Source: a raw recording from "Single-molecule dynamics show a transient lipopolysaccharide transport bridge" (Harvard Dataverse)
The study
The authors label one subunit at a time (LptA, B, C, D or E) of the machine that carries lipopolysaccharide from the inner to the outer membrane, and follow single molecules in bacteria (inferred to be live Escherichia coli) by TIRF, which lights only the cell side next to the coverslip.

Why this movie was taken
It is one of many recordings made to compare subunit motion or spot lifetime between conditions. Here cells carry an arabinose-inducible LptC-LptA fusion, induced according to the file name (concentration unknown); uninduced controls were filmed separately. Yellow to white: labelled LptB, the cytoplasmic ATPase of the inner-membrane complex (identity inferred from strain number; dye unknown). Blue: cell bodies from one inverted phase-contrast still taken about 20 s earlier and repeated in every frame, so it cannot show change and may be offset. 150 frames, 0.10 s apart, 0 to 15.2 s of a 41 s recording; no stimulus during filming. Crop 30.7 µm wide, 0.080 µm per pixel, smoothed, static background subtracted, fixed contrast, no bleach or drift correction. Spots are diffraction-limited, may vanish by bleaching, blinking or leaving the lit zone, and some may be dye on the glass. Brightness and counts are not comparable between movies.

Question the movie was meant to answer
How do individual LptB spots behave (mobile or stationary, and for how long) when the LptC-LptA fusion is expressed?

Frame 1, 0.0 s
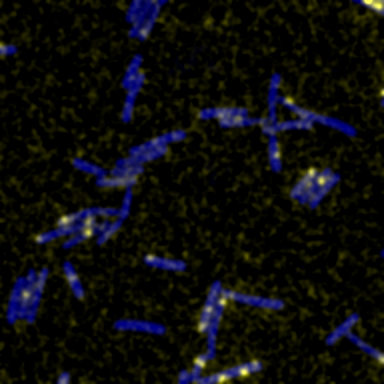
These are probably live *E. coli*, whose envelope is maintained by a protein machine that carries lipopolysaccharide (LPS) to the cell surface. From other work, a pair of LptB ATPases on the cytoplasmic face of the inner membrane powers LptF and LptG, which extract LPS and pass it to LptC. LptA then links LptC to LptD/E in the outer membrane, forming a bridge across the periplasm. LptB in an unbridged inner-membrane complex should diffuse, whereas bridging should tether it to the nearly immobile outer-membrane proteins. Spot motion and lifetime can therefore report on bridging, though bleaching also limits lifetime. The induced LptC-LptA fusion joins two links covalently; it might stabilise bridges, or compete with the native parts and form faulty ones.

At this instant, labelled LptB appears as sparse, discrete spots: two bright ones in a raft of side-by-side cells, several in the lower cell groups, some near poles and others along the cell bodies, while many cells show none. Fainter haze over some cells could be fast-moving LptB, out-of-focus signal or autofluorescence. Empty cells need not lack LptB, since TIRF lights only their near side and labelling may be sparse. One frame cannot separate tethered from diffusing molecules; persistence in place will be the test.

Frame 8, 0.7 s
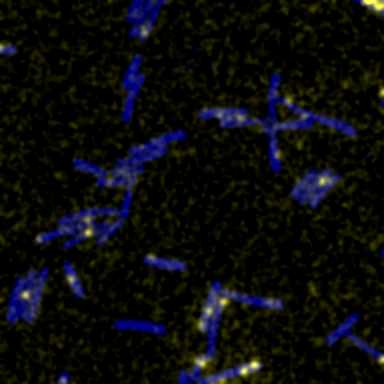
Several LptB molecules hold their positions for the whole 0.7 s, behaving as if anchored. The inner spot in the raft, the one in the lower-left cluster and others beside cell junctions stay within roughly a spot width. A freely diffusing inner-membrane complex would typically wander about half a micrometre in that time (assuming around 0.1 µm²/s), so these are candidates for LptB held in bridges through LptC and LptA to LptD/E. Slow complexes or dye on the glass could look similar over so short a time.

Other LptB signals end or shift. The raft's edge spot is last clear at 0.2 s, and a spot in the left-hand cell group also fades by about 0.4 s, both without a visible departure track. That fits bleaching or blinking as well as release into fast diffusion. In the brightest lower cell, signal redistributes toward one pole, suggesting mobile LptB, though overlapping molecules prevent tracking. Whether the fusion causes either behaviour cannot be told here.

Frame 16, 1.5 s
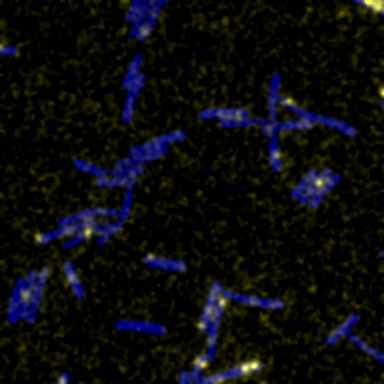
LptB splits here into molecules that stay put and one site where the signal shifts. LptB at the junction of the angled cells, in the larger left-hand group and at several poles has kept its place for about 1.5 s, by which time a free complex would typically have wandered about 0.8 µm (same assumed rate). That strengthens the case for anchoring, probably through a bridge, though dye on the glass remains possible.

The raft's inner LptB dims at 0.8 s, then returns brighter by 1.0 to 1.1 s about 0.3 µm from its 0.7 s position and holds there. A sudden shift followed by rest fits one complex slipping its tether and being caught again nearby, but the higher brightness after the gap fits a second labelled molecule taking over equally well.

In the brightest lower cell, LptB remains concentrated near one pole, so the earlier redistribution has not continued. LptB in the cell at the field's edge stays bright until 1.1 s and is gone in the next frame without a track. A loss in a single step favours one dye bleaching or blinking, without excluding release.

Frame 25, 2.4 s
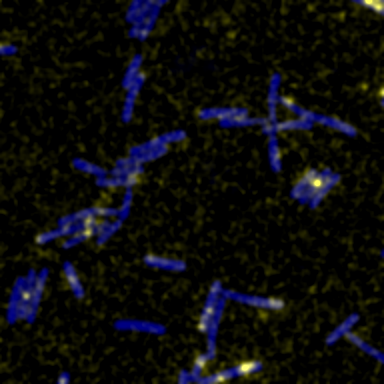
The LptB molecule at the junction of the angled cells ends its stationary phase abruptly: it stays bright and in place to 1.8 s and is gone by 2.0 s. Such an all-at-once loss suggests one dye bleaching or blinking, though release from a bridge into fast diffusion is not excluded. The dimmer LptB signal about 1.3 µm away in the neighbouring cell was already present, and a jump that long is unlikely in 0.2 s, so it is another molecule.

The raft's inner LptB now holds within about a spot width of its new position. A local tether, brief confinement or replacement by a second molecule would all fit. LptB inside the left-hand raft and in the larger left-hand group also keeps its place through 2.4 s, when a free complex would typically have moved about 1 µm, strengthening the case for anchoring. In the brightest lower cell, LptB signal keeps shifting near the same pole, consistent with local mobility or overlapping, blinking molecules.

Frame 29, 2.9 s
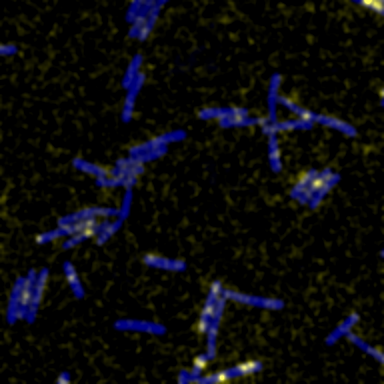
LptB again mixes persistent anchoring with brief appearances and losses. The raft's inner molecule has held within about a spot width since 1.0 s, although its brightness fluctuates; over those 1.9 s a free complex would typically wander nearly 0.9 µm (same assumed rate). That favours a tether, probably a bridge to LptD/E, but dye on the glass would also stay put. A spot in the larger left-hand group persists too.

Among the crossing cells, LptB near one cell's end weakens while another signal emerges nearly 2 µm away, at a cell contact. Both are visible at 2.7 and 2.8 s, so this is not one molecule travelling between them. The newcomer may have slowed, recovered from a dark state or entered the lit zone.

A polar LptB signal in the angled cells fades by 2.7 s without a track, fitting bleaching, blinking or release. In the brightest lower cell, LptB signal weakens near the pole and strengthens farther along the body; several molecules probably overlap, so net movement is unproven.

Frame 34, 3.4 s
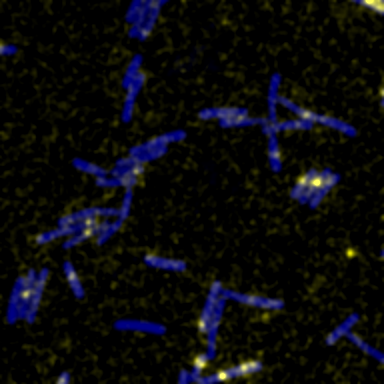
LptB anchoring continues in the raft, where the inner molecule brightens and dims but stays within about a spot width. It has now held for 2.4 s, during which a free complex would typically wander about 1 µm (same assumed rate). A second LptB signal about 1.2 µm away, at the raft's edge, is clear at 3.1 s, weak at 3.3 s and bright again at 3.4 s at nearly the same place. Because the inner molecule is visible throughout, this is not one molecule hopping between sites; blinking or repeated short visits would fit.

In the angled cells, a second dwell ends: the LptB molecule inside the neighbouring cell, fixed since the start, is lost between 3.1 and 3.2 s without a track. Like the junction molecule before it, it could have bleached or let go.

A new spot appears 2 to 3 µm from the nearest imaged cell, faint at 3.3 s and bright at 3.4 s. It is probably free dye or debris settling on the glass, which shows that not every compact spot is LptB in an envelope, although a cell that arrived after the phase still is possible.

LptB in the left-hand raft, the larger left-hand group and at the crossing cells' contact stays put, prolonging those candidate tethers.

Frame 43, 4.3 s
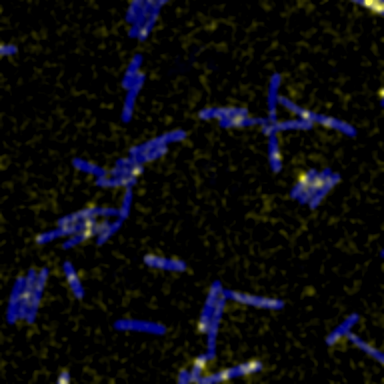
LptB keeps returning to the same places in the envelope, so a spot's disappearance here need not mean that its complex came apart. At the raft's edge, LptB fades after 3.5 s, is barely above the cell's haze from 3.8 to 4.0 s, then strengthens at 4.1 s and is bright by 4.3 s, within about 0.3 µm of its old site. A blinking dye on a tethered complex fits, as does a second LptB visiting the site. The inner molecule dims as the edge one returns, but both are visible at 4.1 s, again arguing against a hop.

In the crossing cells, LptB at the contact stays put while a new signal appears at 3.6 to 3.7 s about 1.9 µm away, in the long cell. It is bright at 3.9 s, faint at 4.0 s and bright again at 4.1 s in the same place, which again suggests blinking or recapture. The left-hand raft's long-held LptB flickers, with no lasting loss.

The off-cell spot is gone by 3.7 s, favouring briefly adsorbed dye over a late-arriving cell.

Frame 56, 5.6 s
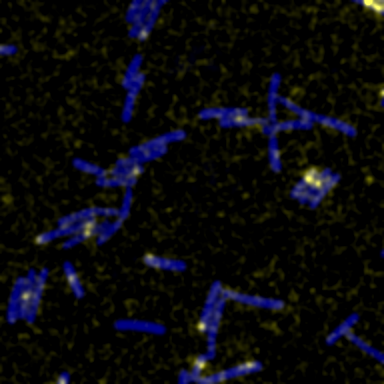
The raft now shows LptB in two states side by side. The inner molecule keeps its place, within about a spot width since 1.0 s, although a free complex would typically wander about 1.4 µm in that time (same assumed rate); a bridge tether or dye on the glass still fits. The edge LptB signal instead shifts inward and partly back, ending roughly 0.5 µm from its 4.3 s position. One weakly held or unbridged complex, or several molecules blinking in turn, could produce this, and a single tethered, blinking complex fits less well.

In the crossing cells, LptB at the contact stays in place to 4.9 s, weakens unevenly and is lost by 5.6 s, ending a dwell of over 2 s. The signal 1.9 µm away brightens at 4.7 s and is gone by 5.2 s. In the lowest long cell, LptB that had sat midway along the body since about 2.9 s is lost just after 5.1 s. None leaves a track, so bleaching and release remain equally open.

The left-hand raft's LptB stays in place throughout.

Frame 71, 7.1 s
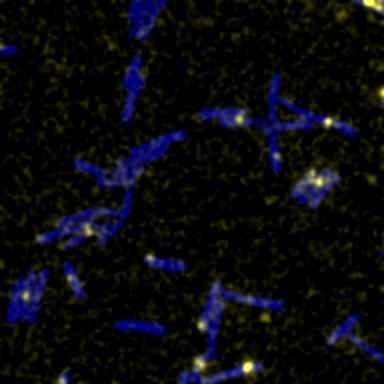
LptB shows both long dwells and new arrivals. The raft's inner molecule still keeps its site after about 6 s, when a free complex would typically wander over 1.5 µm (same assumed rate), so a bridge tether remains plausible. Edge LptB drops out at 5.9 s, is bright again at 6.0 to 6.1 s, then fades and is only weakly visible by 7.1 s; blinking or repeated brief capture would look like this.

In the cell pair beside the crossing cells, LptB brightens into a compact spot at 5.9 to 6.0 s and stays within about a spot width to 7.1 s. In the long crossing cell, LptB reappears at 6.2 s at the site it used before 5.2 s, dims, then brightens at 7.1 s. In the brightest lower cell, the formerly shifting signal gathers into a compact spot from 6.2 s and stays there. Mobile LptB captured into a bridge would fit all three, but so would overlapping molecules brightening or entering the lit zone.

A faint spot about 2.4 µm outside the raft stays in place for the whole interval, and another appears off-cell by 6.9 s. Dye on glass can thus also dwell, so immobility alone does not prove bridging.

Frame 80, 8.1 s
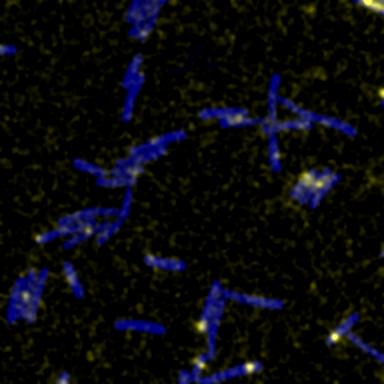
LptB again shows a brief stop, a new arrival and long dwells. In the long crossing cell, LptB is bright at 7.1 s but gone by 7.3 s without a track, so this visit lasted about 1 s at most. Bleaching, blinking or a short-lived capture would all fit. Near a pole of the T-shaped pair, LptB is faint at 7.8 s and bright by 8.1 s, within roughly 0.3 µm. A mobile complex slowing there is possible, but so is dye recovery or entry into the lit zone.

The raft's inner LptB still holds its site, now for about 7 s. Edge LptB strengthens at 7.5 s, weakens, then brightens at 8.1 s while the inner spot remains, again arguing against a hop.

In the brightest lower cell, LptB dims after 7.5 s but keeps its place within about a spot width, so stable capture near the pole remains plausible. LptB in the pair beside the crossing cells also holds. The off-cell spot seen at 7.1 s is gone by 7.3 s, as expected for briefly adsorbed dye.

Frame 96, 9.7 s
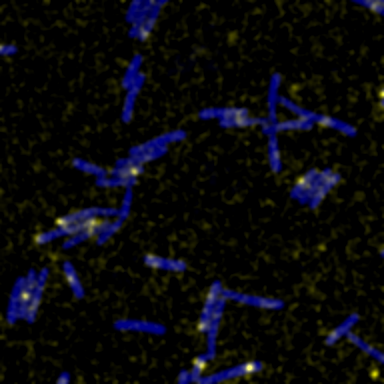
LptB ends two dwells of very different lengths here. The raft's inner molecule, in place since about 1.0 s, is bright at 8.1 s and absent from 8.4 s onward. A single dye bleaching after about 7 s would look like this, as would its bridge coming apart, so this is a minimum tethering time if it was one bridged complex. Edge LptB also vanishes at 8.4 s but returns at 8.6 s and stays within about 0.4 µm, consistent with blinking or recapture; having been visible beside the inner spot at 8.1 s, it need not be that molecule relocated.

At the pole in the T-shaped pair, LptB holds its place from 7.8 s to 9.2 s and is lost at full brightness by 9.4 s. That abrupt loss favours bleaching or blinking, without excluding release.

In the larger left-hand group, LptB newly appears at a cell end by 9.4 s, while the left-hand raft's long-held LptB stays put. A new off-cell spot again cautions that dye on glass can mimic anchoring.

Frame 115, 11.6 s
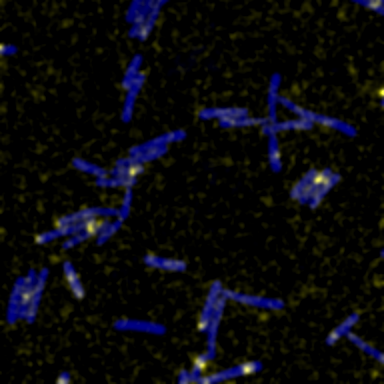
LptB in the raft becomes mobile or is replaced. The edge molecule holds its site through 10.3 s, but signal then spreads inward, splits into two adjacent spots at 11.0 s, and is one bright spot about 1.4 µm from the edge site at 11.6 s. Because two spots coexist, at least two molecules probably contribute, so blinking in turn fits as well as a complex escaping its tether and diffusing.

Elsewhere, LptB near the crossing cell's lower pole keeps the place it has held since the first frame. LptB in the long crossing cell is bright again by 10.0 s and lost by 10.6 s, within about 0.3 µm of its visits near 4, 6 and 7 s. A fixed partner recapturing LptB would explain such returns, as would one tethered complex whose dye blinks. Near the pole of the lowest long cell, LptB has stayed compact since 6.2 s, when a free complex would typically wander almost 1.5 µm (same assumed rate), favouring tethering.

An off-cell spot that appeared at 8.2 s flickers in place until about 11.5 s, and the faint one beyond the raft lasted about 4 s before its loss at about 10 s. Dye on glass can thus mimic a tether for several seconds.

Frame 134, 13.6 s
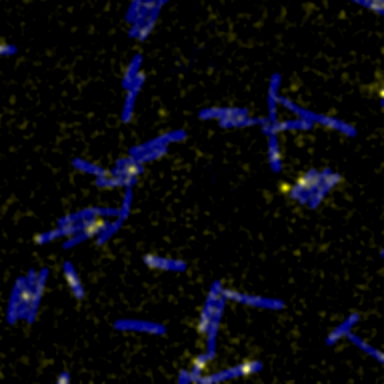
LptB in the raft pauses, then its signal changes site. The bright inner molecule holds within about a spot width from 11.6 to 13.3 s, when a free complex would typically wander about 0.8 µm (same assumed rate). By 13.6 s it is gone and LptB shines about 1.4 µm away at the raft's margin. That is too far for ordinary diffusion in 0.3 s, and at 13.5 s both sites glow, so loss of one molecule and appearance of another is likelier than a released complex moving there. The pause therefore fits temporary bridging, but its end may be bleaching or blinking.

Just outside the raft, a spot faint at 13.3 s is bright by 13.6 s, again probably dye on the glass.

LptB near the lowest long cell's pole has now kept its place for over 7 s, LptB at one site in the central cell cluster for nearly 6 s, and LptB near the crossing cell's lower pole since the start, strengthening all three as tether candidates. In the larger left-hand group, LptB alternates between merged and paired spots, suggesting at least two neighbouring molecules rather than one moving complex.

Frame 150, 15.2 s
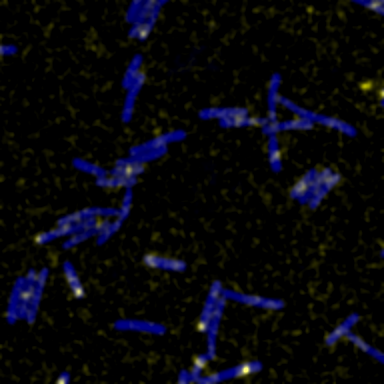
LptB keeps both behaviours to the end: long dwells at some sites and short visits elsewhere. Near the crossing cell's lower pole, at a cell end of the larger left-hand group and inside the left-hand raft, LptB sites have stayed occupied for all 15 s, when a free complex would typically wander about 2.5 µm (same assumed rate); near the lowest long cell's pole the dwell is 9 s. Bridging to LptD/E remains a good candidate. However, the 15 s sites stay steady, with no bleaching step, so each may hold several molecules, or fluorescence other than single LptB.

At the raft's margin, LptB is lost by 13.9 s, returns faintly at 14.4 s and brightly at 14.9 s within about 0.3 µm, then fades, as blinking or recapture would look. In the short cell beside the left-hand raft, LptB appears at one pole and stays, about 1.2 µm from the mid-body LptB, which has not moved, so this is another molecule. In the larger left-hand group, the brighter of two paired LptB spots is lost abruptly at 14.7 s while its neighbour lingers faintly.

An off-cell spot flickers in place from 13.9 s, so dwell alone cannot prove bridging. The fusion's effect needs the uninduced controls.

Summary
LptB is the cytoplasmic ATPase that powers LPS extraction from the inner membrane. From other work, a bridge through LptC and LptA to LptD/E carries LPS onward and should tether the complex, whereas unbridged complexes should diffuse; another envelope-spanning bridge does slow its inner-membrane partner in this way (PMC5852019). Here LptB appears mostly as stationary spots with widely varied dwells. At least seven sites, near cell ends, at contacts and inside the left-hand raft, stay occupied for all 15 s. The right-hand raft's inner molecule shifts about 0.3 µm by 1.0 s, then holds until it is lost at 8.2 to 8.3 s. LptB near the lowest long cell's pole holds from 6.2 s to the end, LptB in the pair beside the crossing cells holds from about 5.9 to 9.3 s, and LptB at the crossing cells' contact stays for over 2 s (lost by 5.6 s). Edge LptB in the raft flickers, shifts and gives way to other spots, probably from several molecules. Losses are often abrupt, without tracks, on cells and off them alike, so bleaching and blinking probably cause many, and release is unproven.

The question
Partly. With the fusion induced, most resolved LptB spots are stationary, for under 1 s to at least 15 s. Glass-bound dye explains some dwells: off-cell spots lasted up to about 4 s. It explains the longest poorly, because every clear site held for the whole movie lies on a cell, although cells cover only about an eighth of the field. Those sites also show no bleaching step, so they may be clusters or cell-bound fluorescence rather than single bridged complexes. Mobility is less certain: the edge signal's roughly 0.5 µm shift by 5.6 s may be one complex or several blinking molecules, and fast LptB could blur into haze. Two uninduced recordings also contain many spots held for over 14 s, so long dwells do not require the induced fusion; whether it changes their share or length cannot be told from these few fields.

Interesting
First, the longest LptB dwells sit largely near cell ends and contacts. In other work, old outer-membrane proteins collect at poles (PMC9242858), so bridges might persist there; aggregates could look alike. Low confidence. Test: co-image LptD with LptB and map many cells.

Second, LptB signal returns to the same sites after dark gaps, as in the long crossing cell, where it reappears within about 0.3 µm near 4, 6, 7 and 10 s. This could mean recapture by a fixed LptD/E, but blinking is likelier, since off-cell spots also recur. Test: measure blinking in fixed cells and use two-colour LptB labelling.

Third, cells differ greatly: the lowest long cell shows several spots at 0.0 s, while an isolated cell nearby shows no distinct spot in the whole movie. Uneven labelling, LptB amount or lit area could explain this. The difference is clear, its cause uncertain. Test: measure total LptB and fusion level per cell.

